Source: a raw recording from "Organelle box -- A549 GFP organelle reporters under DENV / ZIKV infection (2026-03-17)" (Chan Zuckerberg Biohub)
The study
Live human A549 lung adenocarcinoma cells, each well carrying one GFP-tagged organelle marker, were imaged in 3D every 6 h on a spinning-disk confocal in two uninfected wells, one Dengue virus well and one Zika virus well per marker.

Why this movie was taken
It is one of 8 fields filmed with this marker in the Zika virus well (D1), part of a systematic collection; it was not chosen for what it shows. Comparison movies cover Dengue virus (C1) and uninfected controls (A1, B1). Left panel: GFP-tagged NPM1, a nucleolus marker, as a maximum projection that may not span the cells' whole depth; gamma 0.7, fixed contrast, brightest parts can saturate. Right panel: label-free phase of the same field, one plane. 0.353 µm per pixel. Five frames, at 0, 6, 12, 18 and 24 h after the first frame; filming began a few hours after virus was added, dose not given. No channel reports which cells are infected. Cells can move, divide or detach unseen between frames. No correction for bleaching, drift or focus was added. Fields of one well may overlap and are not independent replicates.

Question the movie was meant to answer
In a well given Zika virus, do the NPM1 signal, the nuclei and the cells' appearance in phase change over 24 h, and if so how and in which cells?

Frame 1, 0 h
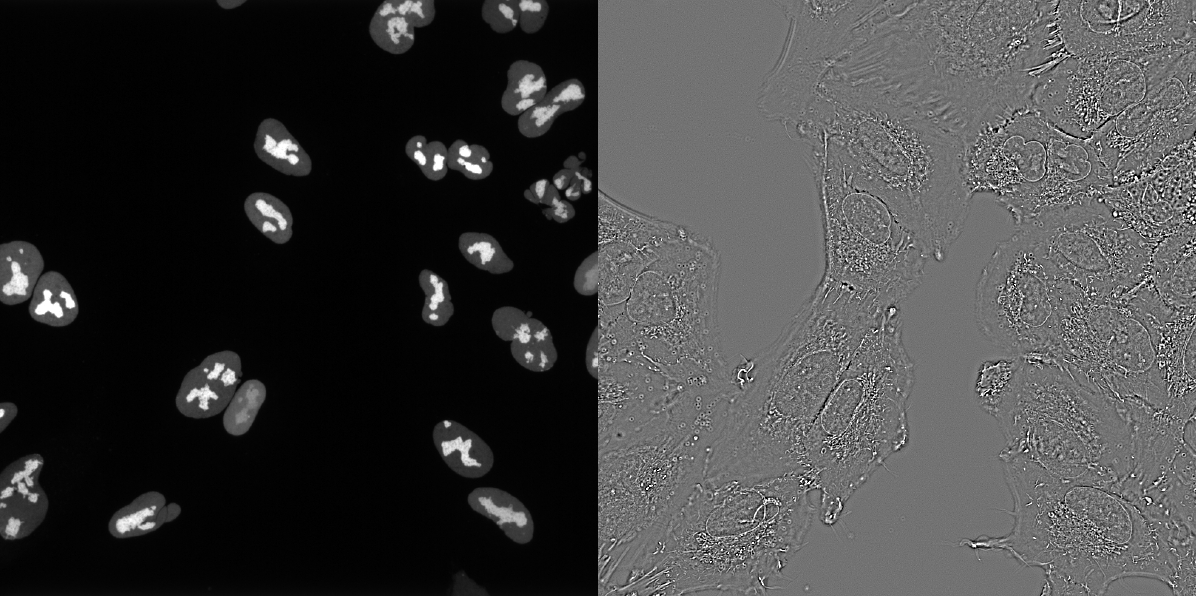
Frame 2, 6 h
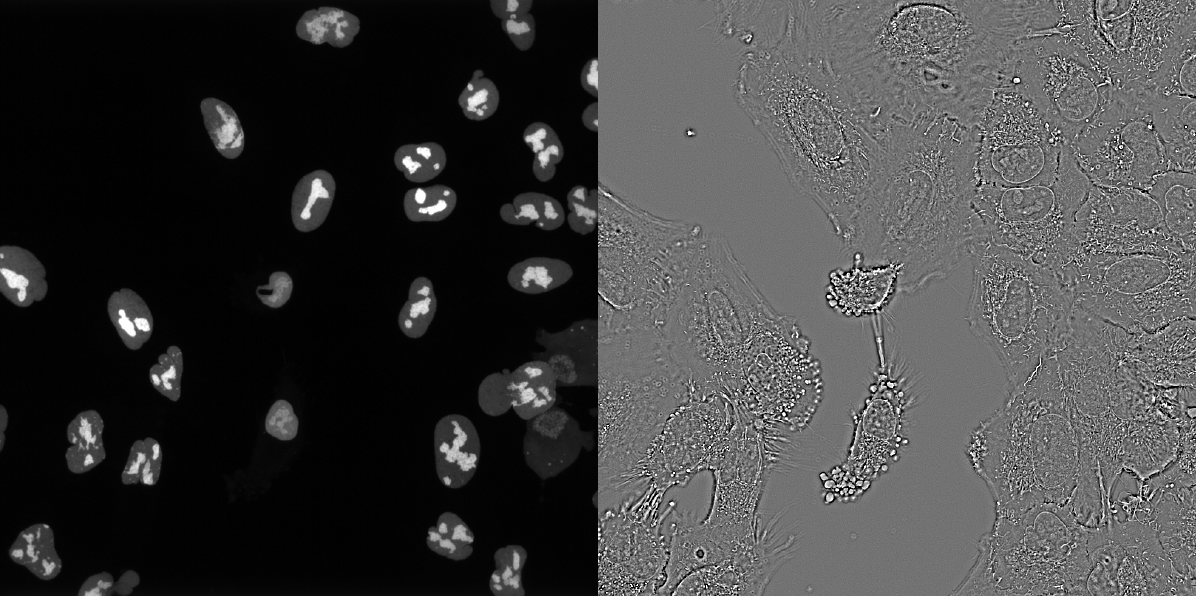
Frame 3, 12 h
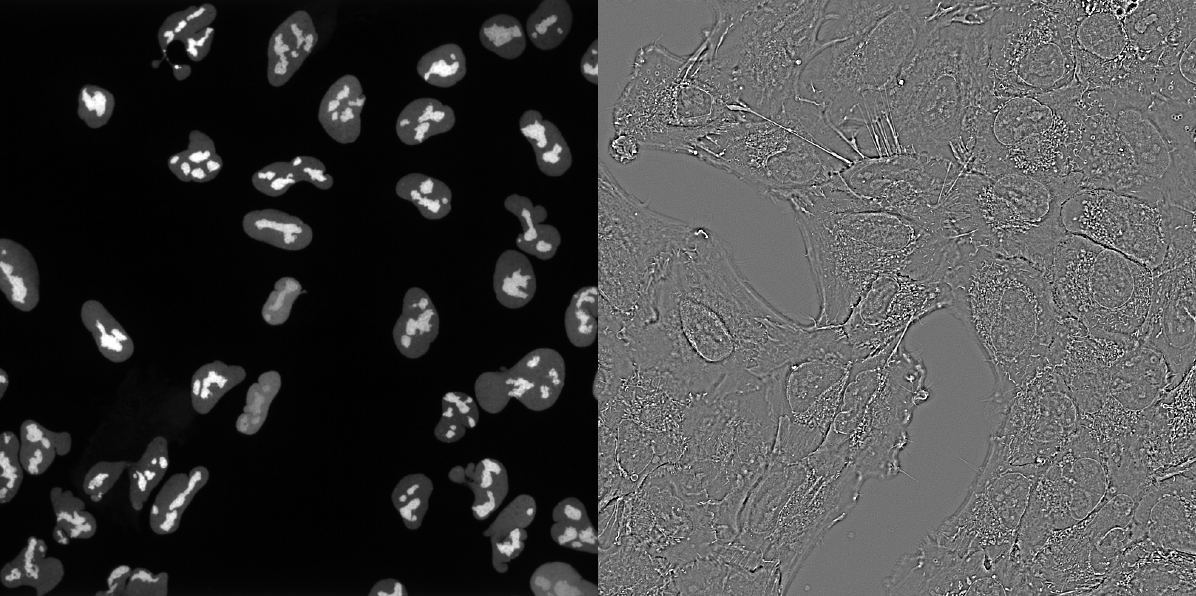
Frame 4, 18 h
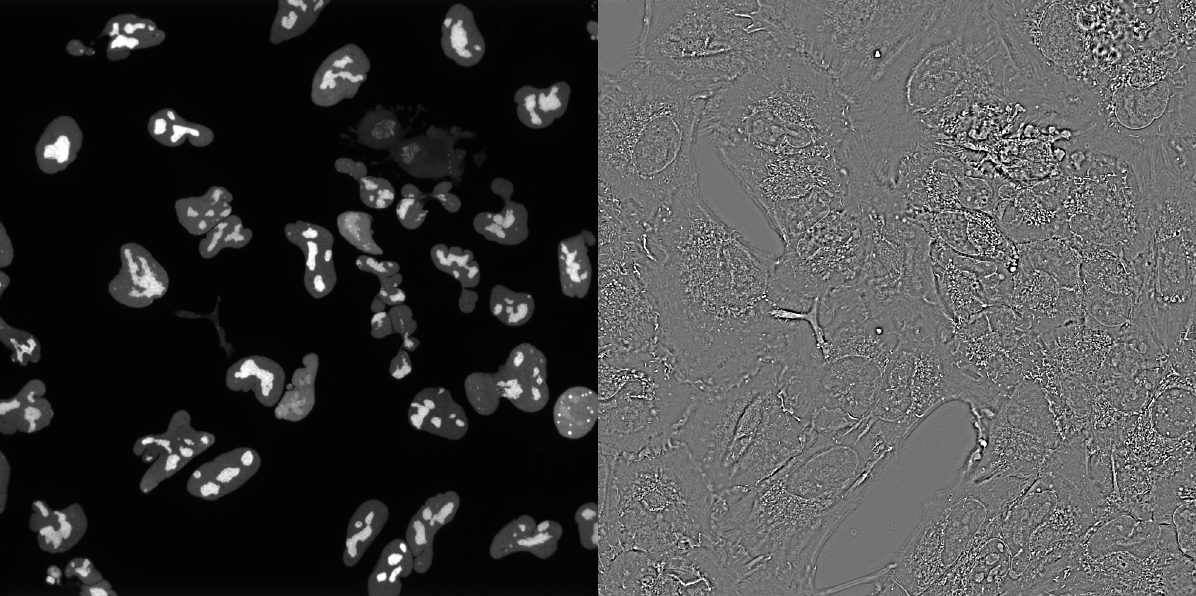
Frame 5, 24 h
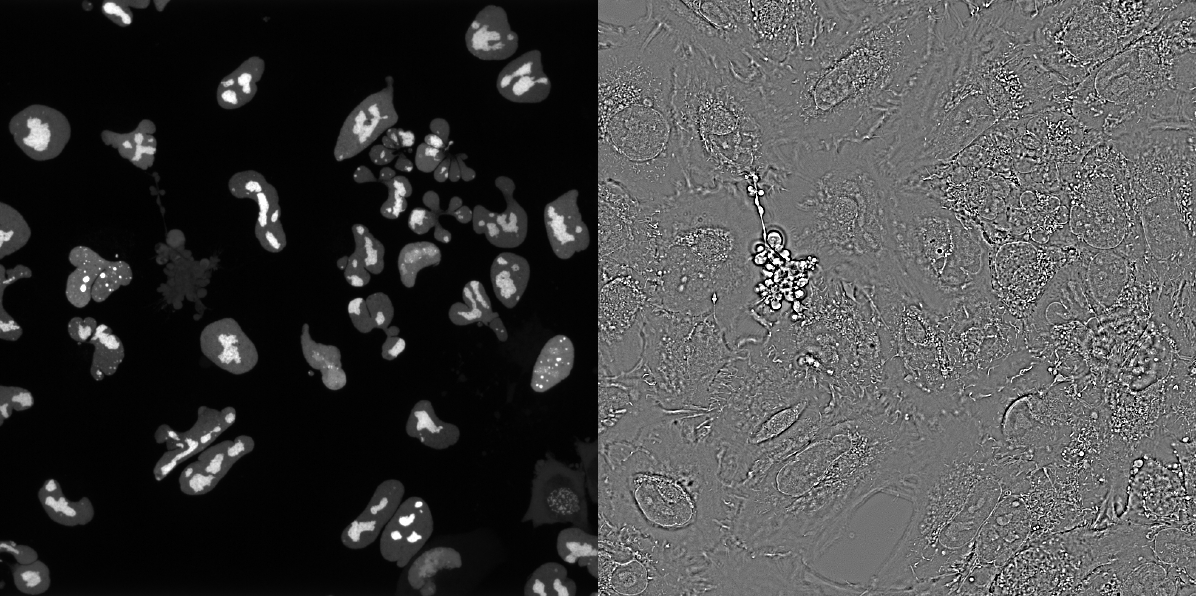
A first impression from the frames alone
Nuclei become lobed, budded and fragmented across the sheet while nucleoli stay large and bright. Seen: smooth oval nuclei dominate at 0-6 h, whereas stalked buds, deep clefts and strings of small pieces are common at 18-24 h, mostly with intact NPM1 bodies. The earlier measurements give narrow lobes and fragments rising from about 6% to 15% of nuclear area, 4% to 14% in a second field of this Zika well, and 4-6% at 24 h in three uninfected fields. Inference: nuclear shape is being disturbed without loss of nucleolar NPM1 retention. Virus-driven cytoplasmic remodelling, faulty mitosis and crowding all remain possible, and only one virus well was filmed.

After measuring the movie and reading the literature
Zika-well nuclei become lobed in crowded patches
In two fields of one Zika-treated well, about 20 of 68 nuclei were stalked, many-lobed or in pieces after a day of filming, against 3 of 49 in uninfected wells and 6 of 37 in a Dengue well, but the excess was in crowded patches and it is not known whether the lobed cells were infected.

What cannot be settled comes first. No channel shows infection, only one Zika well was filmed, and the single available test for a viral compartment, phase texture inside nuclear concavities, gave the same answer in every condition. The shape change is seen; its cause is not.

In this field, mostly smooth oval nuclei at 0-6 h give way to stalked and lobed ones by 18-24 h. A few form rosettes, with petals on thin stalks, most carrying NPM1 spots; a second field of the same well shows similar forms. Narrow parts rise from 3.8% to 10.5% of nuclear area here and from 2.4% to 9.0% in ZIKV_1, and end at 2.2% and 3.3% in two uninfected wells. In label-hidden scoring, severe shapes at 24 h were 20 of about 68 Zika-well nuclei, 3 of 49 uninfected and 6 of 37 Dengue. The p value for Zika against uninfected, 0.002, ignores that the nuclei share a well.

Several results narrow this. Uninfected fields had 5 of 26 severe nuclei at 0 h, so these cells have a baseline that varies. UN2_8 rose briefly at 12 h. Counting any lobing, Dengue equals Zika (17 of 37 v 30 of 68), so the change is not shown to be Zika-specific. Above all, lobing rises with local density and the Zika fields are densest. Where numbers are equal, at density 0.10-0.14, 59% of 22 Zika objects against 4% of 23 uninfected are lobed; in sparse areas they hardly differ, and in the densest there are only 14 uninfected objects. Fragments counted as neighbours make this matching imperfect.

Maximum projection can stack lobes or neighbours into one outline, or hide a bridge so one nucleus looks like pieces. It applies to all wells but bites harder in crowded ones. Stalks visible by eye and agreement across thresholds argue against it as the whole cause. Gamma and clipping rule out measuring nucleolar brightness.

The leading explanation, by inference, is nuclear reshaping beside the replication compartment. PMC13288479 places Zika vesicles at the microtubule-organising centre in about 80% of infected A549 cells by 24 h, but the passages I read do not report nuclear lobing. Crowding or well differences are nearly as likely, and faulty mitosis is possible across six-hour gaps. The key ultrastructural paper could not be opened. The deciding test is viral envelope or double-stranded RNA with lamin and tubulin staining in replicate, density-matched wells, scoring infected cells against uninfected neighbours.

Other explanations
1. Crowding or a difference between wells (seeding, position, handling), about 35%. For: lobing rises with local density (coefficient 0.23 at 24 h, CI 0.08-0.38), the Zika fields are densest, and each virus has one well. Against: the 0.10-0.14 bin, with equal numbers. Doubt: pieces of one fragmented nucleus can count as separate neighbours, inflating density, so the matching is imperfect.

2. Faulty mitosis or failed cytokinesis, viral or not, about 15%. For: dividing cells next to lobed nuclei at 18 h; Zika disturbs mitosis in neural progenitors (PMC5180086, abstract). Against: one stalked nucleus appears at 18 and 24 h in the same place (by eye, not tracked). Six-hour gaps hide divisions; not testable here.

3. Apoptotic fragmentation, about 5%. For: a few blebbing cells. Against: most lobed nuclei keep NPM1 bodies and lie in spread cells; no death marker.

4. Projection or segmentation artefact as the whole cause, about 5%. For: touching or stacked nuclei raise the scores, more so in crowded fields. Against: stalks are visible by eye, label-hidden scoring agrees, and Zika stays above uninfected at three thresholds.

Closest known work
Nearest opened: PMC13288479 (passages read; not read end to end). Same: Zika in A549 over about the same time; replication vesicles cluster on one side of the nucleus at the microtubule-organising centre, with a vimentin cage and a microtubule cage round vesicles and nucleus. Differs: it measures the circularity of the vesicle area; the passages read do not report nuclear lobing. What would be left as new is only the nuclear shape change over time.
PMC8699624 (passages read): toroidal Zika viroplasm with microtubules at its core; no match for deformation terms.
PMC10754076 and PMC13517270 (term searches only): perinuclear replication compartments; no match for nuclear shape terms.
PMC5340982 (Cortese 2017, Zika replication factories): could not be opened, so an earlier description there is not excluded.
PMC5180086 (not opened, abstract): mitotic abnormalities in Zika-infected neural progenitors.
PMC3447744 (not opened, opening text): cytomegalovirus gives a kidney-shaped nucleus wrapped round a viral compartment; similar geometry, different virus, single concavity.

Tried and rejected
Phase texture as a sign of a viral compartment in concavities: same in all conditions, so it does not support the mechanism. Zika specificity: not supported, since any lobing is as common with Dengue (17/37 v 30/68, p=1.0). Dengue as a negative control: rejected, DENV_5 rises. Solidity of connected components: same direction but confounded by touching nuclei. First density run failed on a library attribute and was repeated. NPM1 retention as a number: not possible because nucleoli clip. Not run for lack of calls: formal rosette counting, convergence on a point, single-nucleus tracking.

